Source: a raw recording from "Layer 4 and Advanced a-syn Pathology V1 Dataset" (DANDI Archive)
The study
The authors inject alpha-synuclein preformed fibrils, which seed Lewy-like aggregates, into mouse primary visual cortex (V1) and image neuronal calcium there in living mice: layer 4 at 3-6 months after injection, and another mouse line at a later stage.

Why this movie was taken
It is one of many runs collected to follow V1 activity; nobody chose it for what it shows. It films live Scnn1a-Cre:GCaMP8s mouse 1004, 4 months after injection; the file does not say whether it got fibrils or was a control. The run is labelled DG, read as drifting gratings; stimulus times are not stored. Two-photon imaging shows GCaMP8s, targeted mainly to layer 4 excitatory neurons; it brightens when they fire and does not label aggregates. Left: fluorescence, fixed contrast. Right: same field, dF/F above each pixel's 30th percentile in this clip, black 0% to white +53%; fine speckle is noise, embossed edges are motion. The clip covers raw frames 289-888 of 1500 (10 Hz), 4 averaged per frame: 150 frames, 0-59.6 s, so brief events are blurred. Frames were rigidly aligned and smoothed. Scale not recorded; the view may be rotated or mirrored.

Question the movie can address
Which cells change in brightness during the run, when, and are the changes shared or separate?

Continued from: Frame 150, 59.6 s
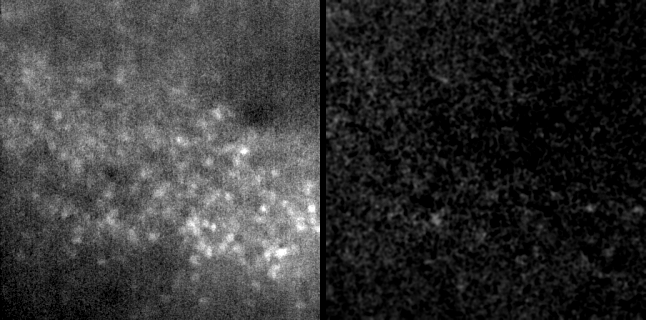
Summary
Layer 4 excitatory neurons in V1 generally combine thalamic input, recurrent excitation and local inhibition, and GCaMP8s reports their recent firing. Here network-wide swings coexist with changing sets of strongly active neurons. The diffuse signal, probably from dendrites, axons and out-of-focus cells, rises and collapses repeatedly, with broad phases near 2.8-4.0, 5.6, 7.2, 11, 14.8, 18-19.2, 22.8, 29.4, 34.4, 45.2, 50.4 and 54.8 s, and weaker ones near 26.4, 38.6 and 58.0 s. Deep lulls fall near 4.8, 12.8-14.0, 20.4, 24.4, 28.4, 32.4, 36.8, 44.4, 48.4-49.6 and 56.4 s. Many of these turns are about four seconds apart.

Some neurons join the shared rises, as several widely spaced cells do at 10.0-10.4 s. Others fire through lulls (one from 8.4 s into the 9.2 s trough), before a rise (33.2, 53.2, 57.2 s) or as the population signal falls (51.2, 55.2 s). The strong early set largely gives way to others, some brief and some long: one low-band neuron fires repeatedly from 29.2 to about 43 s. Stimulus drive, arousal and spontaneous firing could all contribute.

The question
The movie answers this partly. It clearly shows that individual cells change brightness separately: the neuron bursting at 8.4 s, already strong at 0.0 s, outlasts its network's lull, one low-band cell gains at 51.2 s as the surrounding signal falls, and another cell surges at 55.2 s. Each brightens in raw fluorescence too, which supports real firing. Shared changes are also visible, best at 10.0-10.4 s when distant cells rise together, and in the repeated diffuse swings. The in-focus cell pattern is as similar between peaks and lulls as between early and late peaks, and the swings' spatial pattern varies between episodes, so neither a focus shift nor a uniform brightness change readily explains them all. Individual episodes, such as 31.6 and 52.4 s, coincide with small tissue shifts, and flanks often change too, so the neuronal share remains uncertain. The 0.4 s averaging blurs onset order, and without stimulus times the movie cannot say why cells share or differ.

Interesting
1. The strong set turns over, but not completely. The neuron that leads the first 16 s is then mostly quiet yet fires briefly near 29.6, 34.8 and 50.4 s, and an early low-band cell returns near 29.6-33 and 40.4-41.6 s. Unlabelled drift is a poor explanation, because the pattern of other cells stays nearly constant. Adaptation, arousal or different stimuli could be involved. I am confident of the turnover and unsure of its cause. Repeated identical stimuli would test this.

2. The broad swings carry a rhythm of about four seconds, strongest in the first half and weaker but still present in the second. Runs from two other mice in this dataset show a similar period, and across six runs the cycles line up, counted from the start of each raw recording, better than in about 98% of shuffled comparisons. That favours a repeating grating cycle over arousal alone, with moderate confidence; the same mouse's other two runs show it poorly. In layer 2/3 of mouse V1, neuropil responds more reliably to moving gratings than neighbouring cells do [PMC5519560], which fits a diffuse signal more regular than single neurons. Stimulus logs, pupil and running records would settle it.

3. Some neurons begin firing before a broad rise (33.2, 53.2, 57.2 s). They may be early-recruited or simply independent. Confidence that they lead the network is low; faster imaging should test lead times against shuffled data, and targeted photostimulation could test influence.

